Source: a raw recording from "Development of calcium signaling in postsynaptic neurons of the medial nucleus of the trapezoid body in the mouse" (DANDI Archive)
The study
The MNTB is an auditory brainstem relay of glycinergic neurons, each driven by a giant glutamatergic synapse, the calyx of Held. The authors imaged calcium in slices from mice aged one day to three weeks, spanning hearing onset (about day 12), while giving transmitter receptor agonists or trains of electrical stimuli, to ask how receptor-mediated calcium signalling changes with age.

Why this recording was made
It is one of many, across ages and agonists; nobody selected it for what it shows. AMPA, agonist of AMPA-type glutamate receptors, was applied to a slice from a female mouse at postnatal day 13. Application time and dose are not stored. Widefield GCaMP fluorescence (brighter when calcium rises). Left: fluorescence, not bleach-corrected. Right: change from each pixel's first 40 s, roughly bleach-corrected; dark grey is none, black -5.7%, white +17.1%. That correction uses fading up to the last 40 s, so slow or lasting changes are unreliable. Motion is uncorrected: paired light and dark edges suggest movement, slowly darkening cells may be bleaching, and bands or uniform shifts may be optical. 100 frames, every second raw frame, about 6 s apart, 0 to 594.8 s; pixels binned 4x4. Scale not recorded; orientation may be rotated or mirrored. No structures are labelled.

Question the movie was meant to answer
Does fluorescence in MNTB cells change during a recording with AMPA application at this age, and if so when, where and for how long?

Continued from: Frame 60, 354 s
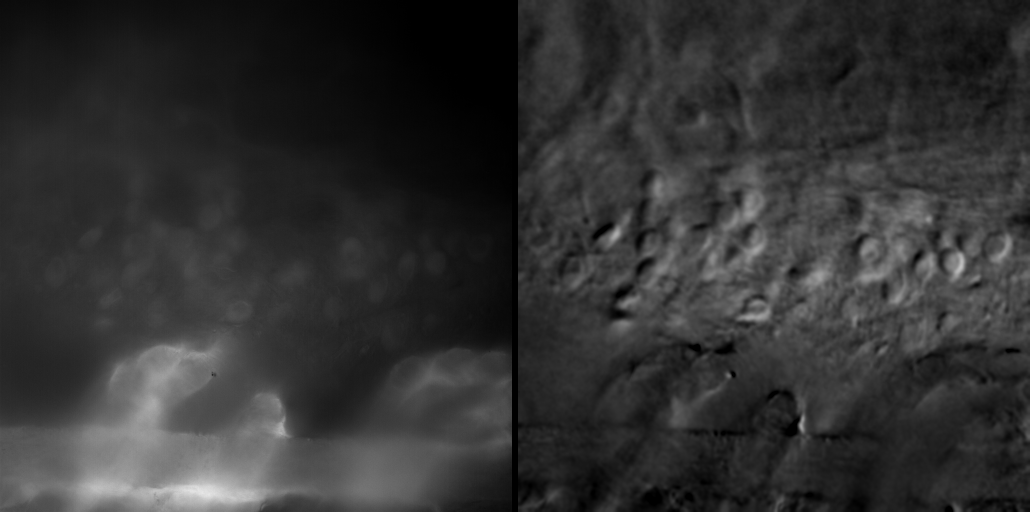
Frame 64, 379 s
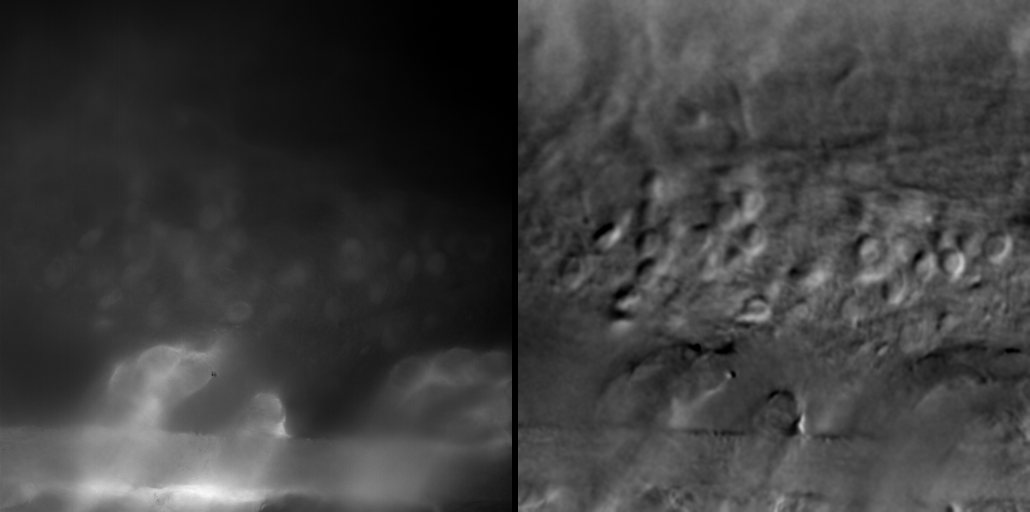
The presumed MNTB neurons show no new calcium response between 354 and 379 s. The same somata keep their rims and bright bodies, and none fills in further. If AMPA raised their calcium from 222 s, these frames show neither a second rise nor a clear further recovery, while the cluster continues its slow drift toward the folds.

What changes is the light around them. The tissue beyond the cluster and the band next to the folds stay dim at 360 s, lift together by 366 s, dip slightly at 373 s and brighten again at 379 s, while the somata between them gain little. Neurons, glia and a bright band on the opposite side of the folds are unlikely to raise calcium in step, so the 354 s drop was probably optical too. Because the bright band gains as well as the dim tissue, uneven illumination fits better than stray light.

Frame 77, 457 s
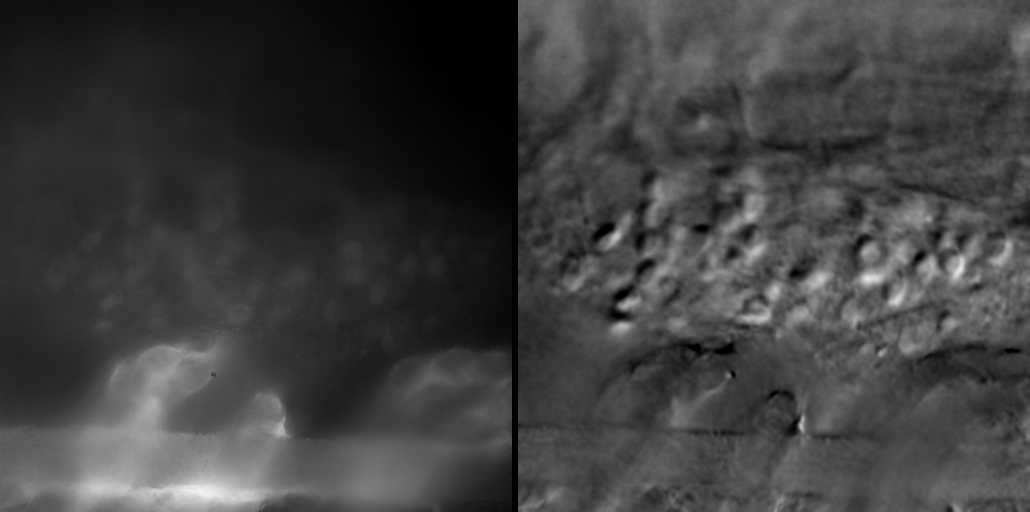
The plane of the slice in focus is changing, and it now dominates what the presumed MNTB neurons show. From about 403 s to 457 s many somata and patches between them brighten gradually, but in the uncorrected fluorescence different cells come into view as others blur. A soma at the end of a thin dark line has become distinct since early in the recording, the body beside the folds gains sharp edges, and the large ring-shaped profile near the early-responding cell separates into two stacked bodies. Over the same period several sharply outlined somata of the other group, bright at 258 s, lose their outlines. The body beside the folds becomes evenly lighter because it is coming into focus, so its filling is not good evidence for calcium entry.

The whole cluster has drifted by about 40% of a soma diameter from its start, mostly toward the folds, while the folds themselves hold nearly steady. Bright and dark patches deepen together as each cell leaves its starting place. Swelling could deform the tissue this way, but slow slice movement explains it equally well. A second calcium rise cannot be excluded, but nothing here requires one.

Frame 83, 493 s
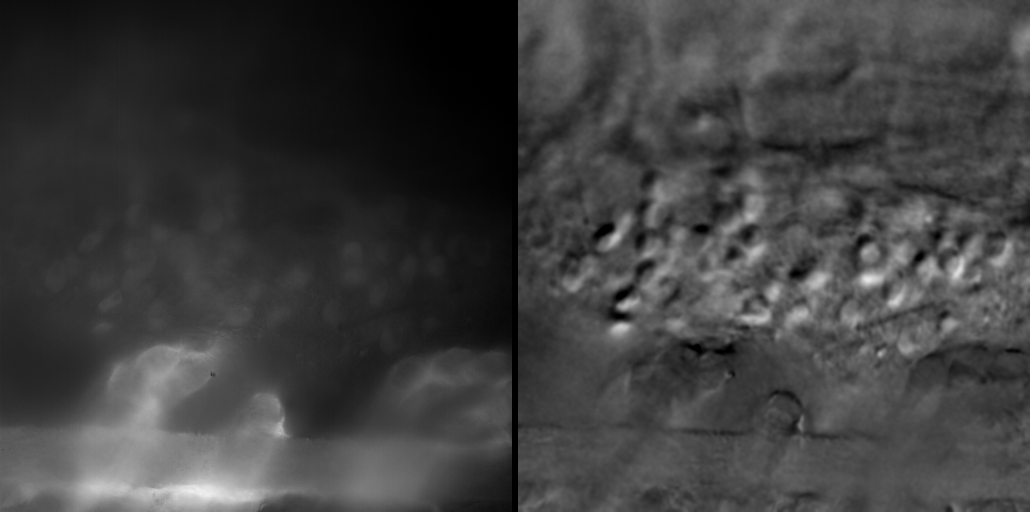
The presumed MNTB neurons show no sign of a new calcium rise from 457 to 493 s, and no recovery that can be separated from focus. The bright bodies in both groups stay in the change map, and the body beside the folds stays evenly lighter, but the somata that were sharply outlined early on continue to blur while those that have come into focus remain distinct. Rings and bright sides now mostly compare a cell with where and how sharply it lay at the start. Lasting calcium entry through a small residual AMPA current, or slow extrusion in stressed cells, could be hidden underneath; the early-responding soma still stands a little above its neuropil, but its margin is shrinking as it loses focus.

The folds relax toward their starting position, their paired borders weakening most clearly by 493 s, while the cluster keeps creeping toward them. Folds and cluster are therefore moving partly independently, so steady or relaxing folds say nothing about whether the somata are still.

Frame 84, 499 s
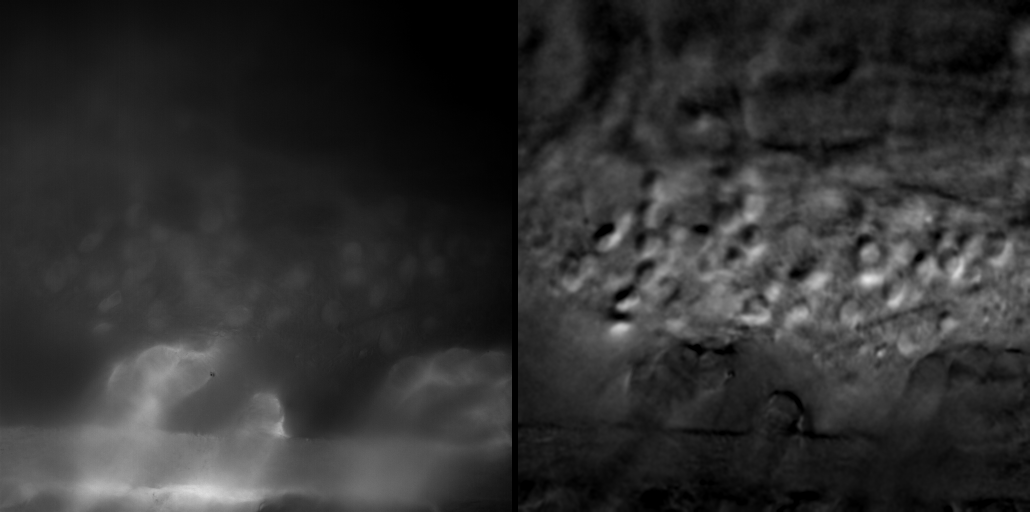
The presumed MNTB neurons do not visibly change their calcium between 493 and 499 s. The same somata keep their bright sides, dark patches and rings, including the ring around a dark centre, and the lighter body beside the folds neither fills further nor fades. If residual AMPA receptor current or slow extrusion is holding calcium up, that balance has not shifted. The unchanged pairing of light and dark fits the lasting displacement or focus change equally well.

The tissue beyond the cluster, the folds and the bright band all darken within this one sample, while the cluster between them loses much less. Such different structures are unlikely to clear calcium together this fast, so uneven illumination, as in the 354-379 s swings, is more likely. The somata now stand out more against the field only because their surroundings dimmed, which should not be read as a stronger response to AMPA.

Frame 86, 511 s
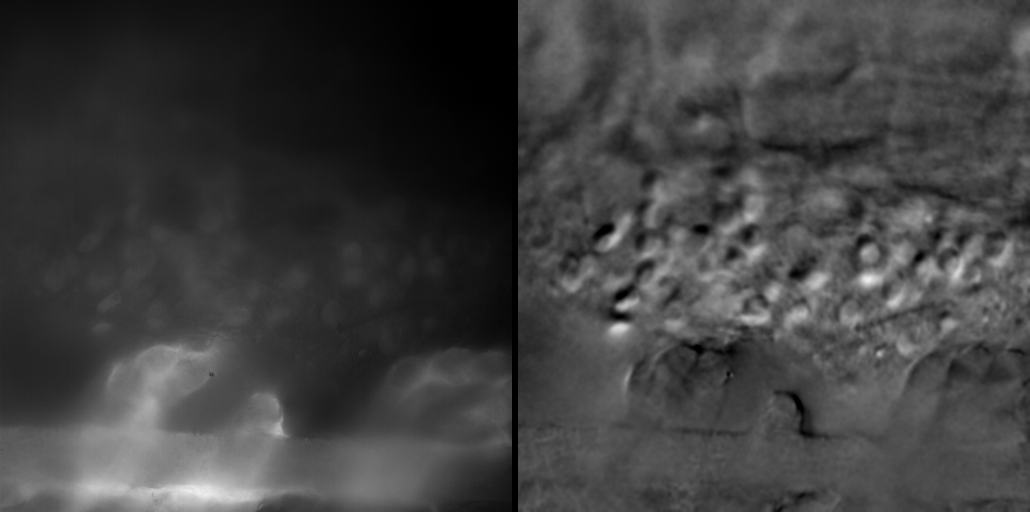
The presumed MNTB neurons show no new calcium rise or recovery between 499 and 511 s. The same somata keep their bright sides, dark patches and rings, and the ring around a dark centre is unchanged. The lighter body beside the folds, if anything, stands out slightly less from its neuropil. Any late calcium elevation is therefore neither growing nor clearly being cleared, and a settled displacement or focus change within the cluster would look just as steady.

The tissue beyond the cluster, the folds and the bright band stay dim at 505 s, then lighten together by 511 s while the cluster gains little. This reverses the 499 s dimming, which supports uneven illumination over calcium signalling in such different structures.

The folds also shift slightly: the small fold's dark edge becomes more continuous as its bright inner streak disappears. Because the somata's rims do not follow, the folds and cluster are probably moving partly independently.

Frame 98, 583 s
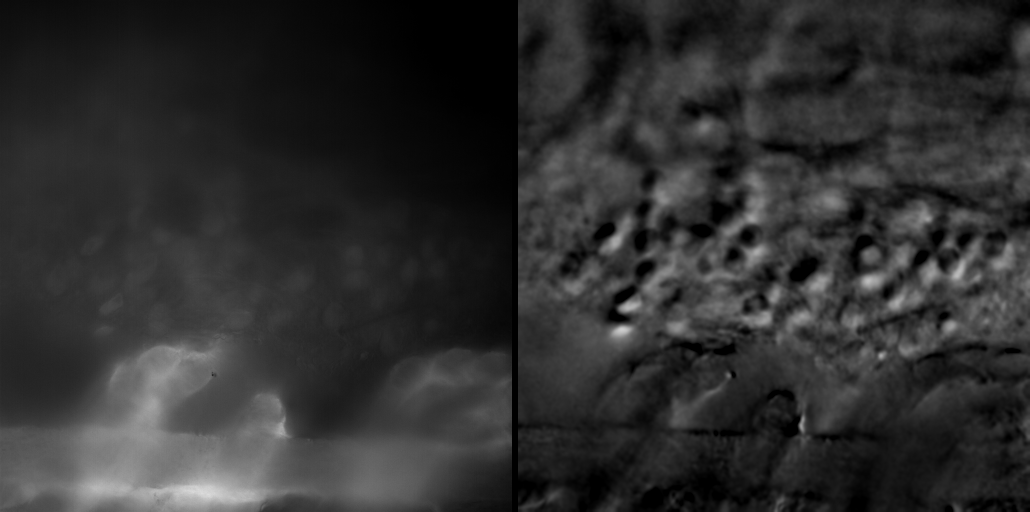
The presumed MNTB neurons show no convincing new calcium rise or recovery between 511 and 583 s, because movement now overwhelms any signal. They change little through 547 s. Then the cluster shifts quickly, from under half to about 60% of a soma diameter away from its start by 583 s, and its dark patches deepen and spread from about 559 s. Those patches largely mark places that somata occupied at the start and have now left. In the uncorrected fluorescence the early-responding soma has blurred into a faint body, several others have lost their outlines, and the former large ring-shaped profile remains two separate bodies. Calcium clearance would dim cytoplasm without moving or blurring cells, so any residual AMPA-driven elevation is hidden.

The folds move in the same interval but by much less: the small fold's dark side edge gives way to a dark crest and a bright base between 559 and 571 s, and the speck's light and dark sides have swapped by 583 s.

By 583 s the tissue beyond the cluster, folds and the adjoining band have all darkened together. Falling illumination, or fading that the bleach correction misses, explains this better than simultaneous calcium extrusion in every structure.

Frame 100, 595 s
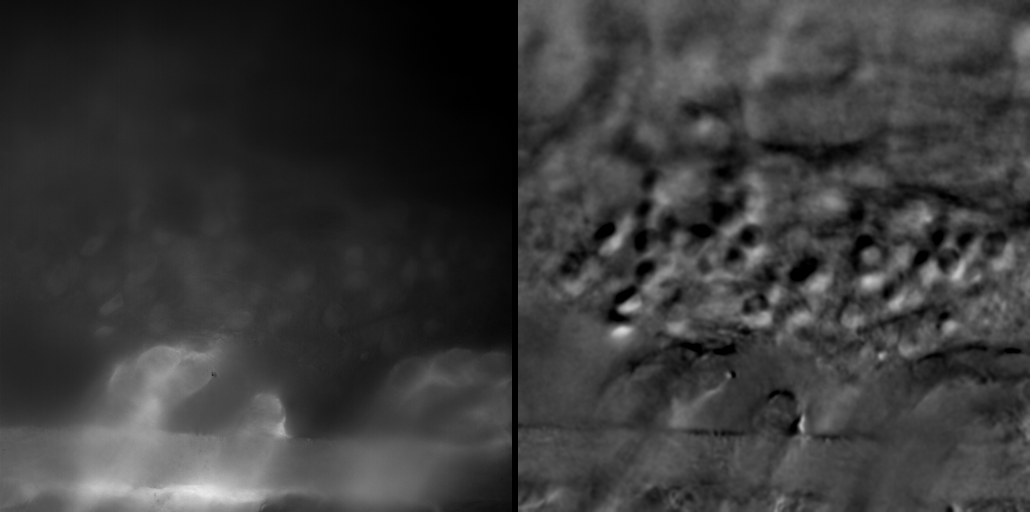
The presumed MNTB neurons end the recording with no new calcium rise and no readable recovery. Between 583 and 595 s the same bright sides and dark patches persist in the change map, with the cluster still displaced by about 60% of a soma diameter and many somata blurred. The folds and speck hold the positions they reached by 583 s.

The tissue beyond the cluster, folds and adjoining band lighten together by 589 s, so most of their darkening at 583 s was fluctuating illumination. The cluster regains less, leaving room for some uncorrected fading or focus loss there.

Overall, calcium entry is the best explanation for the filling of single somata from about 162 s, the largest at 198-210 s, and for the grouped rise from about 216-222 s, because whole cell bodies brightened at different times once movement is allowed for. Sustained depolarisation opening calcium channels could explain these. Some cells faded within tens of seconds and a few stayed raised for minutes, but after about 400 s movement and focus prevent any reading. Without the application time, the link to AMPA stays unproven.

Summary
In the intact circuit, each MNTB principal neuron is driven mainly by one calyx of Held: glutamate opens AMPA receptors, the cell fires and releases glycine. Bath AMPA bypasses the calyx, and the resulting depolarisation can bring calcium in through voltage-gated channels, while pumps, exchangers and buffers oppose the rise.

The presumed MNTB neurons showed no calcium response through about 150 s, although the tissue slid steadily from about 90 s. From 156 s a haze brightened beyond the cluster, spread across it and peaked near 174-180 s. Scattered somata then brightened one by one: one at 162-168 s and again, more strongly, at 198-210 s; others at 174-180 s and 192-198 s. From about 216-222 s two groups of somata and nearby neuropil rose, reaching roughly 1-3% above neuropil at different times up to 258 s.

Some cells then faded within tens of seconds, while the early-responding soma and a neighbour stayed raised for minutes. From about 400 s drift and a changing plane of focus dominated: by 595 s the cluster had moved about 60% of a soma diameter.

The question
The movie answers this partly. Fluorescence in presumed MNTB neurons does change: a few somata from about 162 s, the clearest at 198-210 s, then about a dozen from 216-222 s, best seen by comparing 144 s with 258 s. Followed through the movement, whole cell bodies brighten at staggered times while neighbours stay flat, so calcium entry is more likely than displacement or lighting.

Duration varies. An elongated cell halved within about 20 s and some grouped cells within about 40 s; the early-responding soma was still near 3% above neuropil at about 400 s, after which focus makes the reading unsafe. In another AMPA recording from the same mouse many somata rose from about 160-200 s, whereas in a recording with DHPG the average soma did not rise above its neuropil. That supports a link to AMPA, but without an application time, vehicle control or receptor block it is not proof, and one age cannot show development.

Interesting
Neurons responded in sequence rather than together. One soma peaked at about 210 s, before most of the grouped rise, then stayed partly raised as its neighbours brightened. Receptor number, agonist access, firing or health could set the order. I am fairly sure of the timing, and unsure of the cause. Repeated timed local AMPA puffs, with and without an AMPA receptor blocker, would test whether the same cells lead.

The haze may be an early response of out-of-focus dendrites, neurons or glia. It rose smoothly, gave two to three times more light in the tissue than over nearly empty background, and slightly preceded the somata. But part of it was even, as scattered light would be, and the whole field also brightened with DHPG; confidence is low to moderate. Two-photon imaging with GCaMP restricted to neurons or astrocytes would identify the source.

The cluster drifted partly independently of the folds and different cells came into focus. Sodium, chloride and water entry could be swelling the cells, but the DHPG recording drifted similarly, so slow slice movement is more likely. I am confident about the drift, not the cause. Volumetric imaging with a calcium-insensitive marker, comparing AMPA with vehicle, would separate them.

